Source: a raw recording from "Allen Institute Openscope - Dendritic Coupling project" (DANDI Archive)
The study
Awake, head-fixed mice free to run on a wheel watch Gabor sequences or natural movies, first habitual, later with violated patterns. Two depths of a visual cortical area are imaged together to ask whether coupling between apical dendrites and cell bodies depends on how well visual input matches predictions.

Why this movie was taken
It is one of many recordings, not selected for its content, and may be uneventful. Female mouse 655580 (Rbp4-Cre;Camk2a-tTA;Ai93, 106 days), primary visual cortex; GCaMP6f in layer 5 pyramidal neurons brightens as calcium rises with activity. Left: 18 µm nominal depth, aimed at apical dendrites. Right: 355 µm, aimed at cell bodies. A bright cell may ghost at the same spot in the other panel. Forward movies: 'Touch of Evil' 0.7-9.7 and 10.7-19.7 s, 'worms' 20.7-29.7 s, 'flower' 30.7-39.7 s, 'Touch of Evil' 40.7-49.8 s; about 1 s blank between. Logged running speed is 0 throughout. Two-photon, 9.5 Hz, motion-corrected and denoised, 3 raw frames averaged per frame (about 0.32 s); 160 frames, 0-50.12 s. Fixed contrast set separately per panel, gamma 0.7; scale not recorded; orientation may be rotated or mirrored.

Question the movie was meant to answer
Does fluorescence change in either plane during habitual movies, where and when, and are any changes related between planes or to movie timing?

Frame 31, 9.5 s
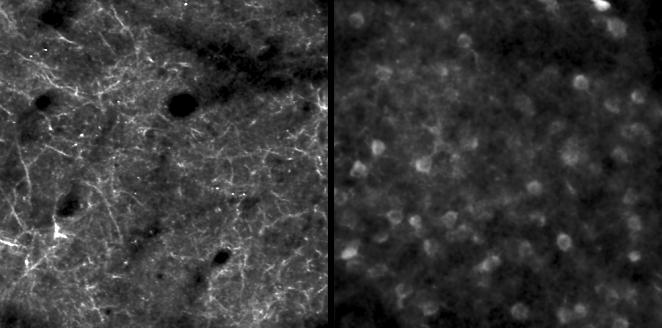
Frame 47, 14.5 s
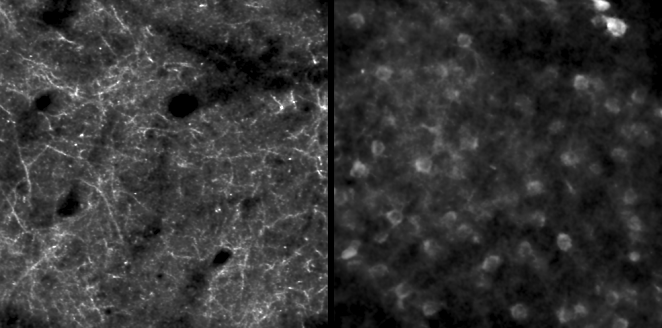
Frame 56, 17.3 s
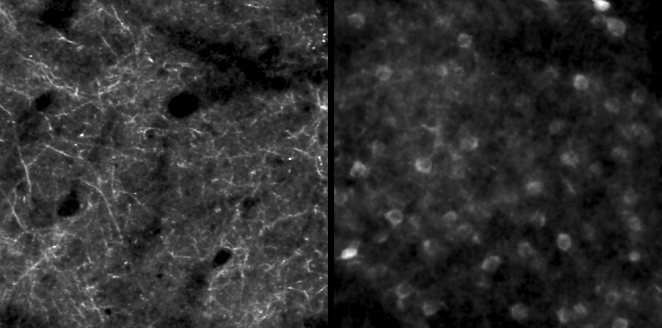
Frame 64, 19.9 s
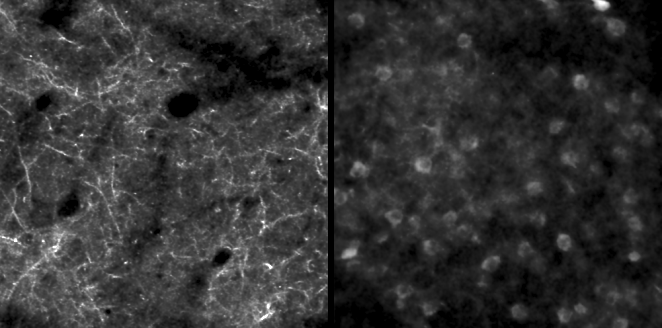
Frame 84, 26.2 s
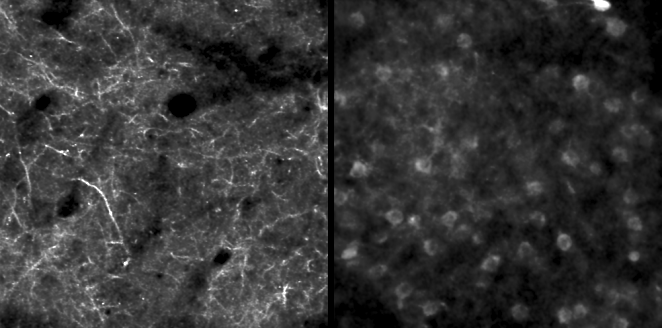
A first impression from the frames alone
A cross-depth group of two compact cells and many of the same isolated puncta recurs 30 s apart in different films. Seen: at 8.2-8.5 s and again at 38.1-38.8 s both cells brighten, the upper one peaking about one frame earlier each time, with overlapping puncta in the tuft plane and fine dots in the deep plane. No lit shaft joins the puncta. Inference: they look more like boutons than a tuft. Possibilities are axon arbors of these cells ascending to layer 1, a co-active layer 5 ensemble, or a reactivated assembly. The upper cell and most puncta do not join at 18.6, 28.7 or 48 s, so the compact cell can fire without the full group.

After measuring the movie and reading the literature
Two deep cells fire with scattered surface dots
In one mouse watching films, two cells deep in visual cortex twice lit up together with many of the same scattered dots near the brain surface; the dots look like swellings on a nerve fibre, but whose fibre is unknown, and neither cell alone accounts for them.

The limit comes first. There are only two joint events, in denoised data averaged over three frames, with no tracing of any fibre. No parent cell can be assigned to the dots.

The observation itself holds. The compact soma S and the upper cell U brighten together at frames 26-29 and 121-125, with U peaking one frame earlier in 2 of 2. Of 13 tuft-plane dots in the first event, 9 return in the second, against 0.08 expected after random displacement. In the reverse direction it is 9 of 38, so the second event contains much that the first does not. The one-frame lead is a matter of peak and decay: the order of half-rise flips, and frames of 0.32 s cannot settle it.

Could processing have made this? Averaging smears timing. Denoising could sharpen or spread spots, but would not by itself choose the same nine places twice and leave them dark in S's separate event. Image shift and duplicated frames are excluded, and five dots tested have no ghost partner. The excerpt, 50 s of a long session, could make two coincidences look like a rule.

The dots are small. No lit piece exceeds 11 px in length in either event, while four other tuft events contain pieces 30-92 px long. Some lie in strings. They resemble the beaded layer 5 axons known in layer 1 (PMC6086213). That they are axonal is inferred, about 75%.

Whose axon? Not S's: S fires at full strength at 48 s with the dots at noise. U fits its two large events, but four smaller U rises, which should lift the dots to about 9-16 units, leave them at -2.1 to 1.3. On day 109 U fired once without them, although that tuft plane is poorly matched. The best match among 159 deep ROIs is another dot, not a soma. I favour the axon of an unidentified cell co-active with S and U, about 55%, and give U's own axon 20%.

A 'reactivated assembly' is not needed. Both events fall about 7.5 s after film onset, and S peaks 7.2-8.0 s after onset in 5 of 5 presentations. That test is post hoc, and S did not keep that timing on day 109.

Recurring compact-spot groups occur in all four movies screened, and axonal contamination of tuft imaging has been warned of (PMC6974354). I found no source paper. The use of the case is as a caution for this kind of labelling, not a new phenomenon.

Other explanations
1. U's own axon: about 20%. For: 2 of 2 large U events have puncta, U is the best-matching soma (r=0.71). Against: 0 of 4 smaller U rises have puncta at the level linear scaling predicts; U fired on day 109 without them (tuft poorly matched). Escape: the small rises may be neuropil, or bouton signal may be non-linear. A bead row towards U shows only in event 2 (4 dots); event 1 has a single dot.
2. S's axon: about 5%. S reaches 127-130 at frame 153 with puncta at noise.
3. Sparse or obliquely cut apical tuft: about 15%. For: small weak pieces near (197,133) light in event 2, though they belong with frames 111-112. Against: no long lit piece in either event.
4. Ghosts, motion, focus, duplicate frames, denoising: together about 5%.
5. 'Reactivated assembly' in the memory sense: not supported. U peaks 7.50 and 7.44 s after film onset in the two events; S's largest peak falls 7.2-8.0 s after onset in 5 of 5 presentations of 3 films. Timing p=0.0002, post hoc, the tightest of about 152 ROIs. Time-locked drive is an alternative; on day 109 S did not keep this timing.

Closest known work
Nearest: PMC6086213 (opened at passages): layer 5 pyramidal axons in layer 1 seen in vivo as thin strings with en passant boutons. Same kind of structure; differs in being structural, motor cortex, no soma and no activity. What is left as new: only the timing of such spots with two deep cells, in 2 events of one mouse.
PMC6974354 (opened at passages): layer 5 V1 soma-tuft imaging; warns that axons or dendrites of other labelled cells contaminate dendrite signals. Same caveat.
PMC5051735 (opened at passages): rat layer 5 regular-spiking cells send local axon to layers I and II/III; in vitro anatomy.
PMC6664352 (opened at passages): review; bouton calcium follows spikes, over 10-fold variation among boutons of one neuron.
PMC8376248 (opened at passages): recurring ensembles in mouse visual cortex, layer 2/3, no axons.
PMC10192216 (opened at passages): sibling dataset.
PMC6727359 (opened at passages): visual cortex reconstructions; passages read did not settle layer 1 axons.

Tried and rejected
- U leads S: rejected; half-rise order flips between the 2 events.
- Puncta overlap by chance: rejected. Negative controls: event 1 against the S-only event 1 of 13, against an unrelated tuft event 2 of 117.
- Puncta follow S: rejected.
- Puncta follow U in a graded way: not supported, 0 of 4 smaller rises. This lowered my first estimate for U's axon from 40% to 20%.
- Bead row linking to U: seen in 1 of 2 events only.
- Ghosts, shift, duplicates: rejected.
- Uniqueness: not supported.
- Not possible here: raw non-denoised data, whole session, 9.5 Hz lag (3 frames are averaged), axon tracing, depth match of days, eye and pupil signals.

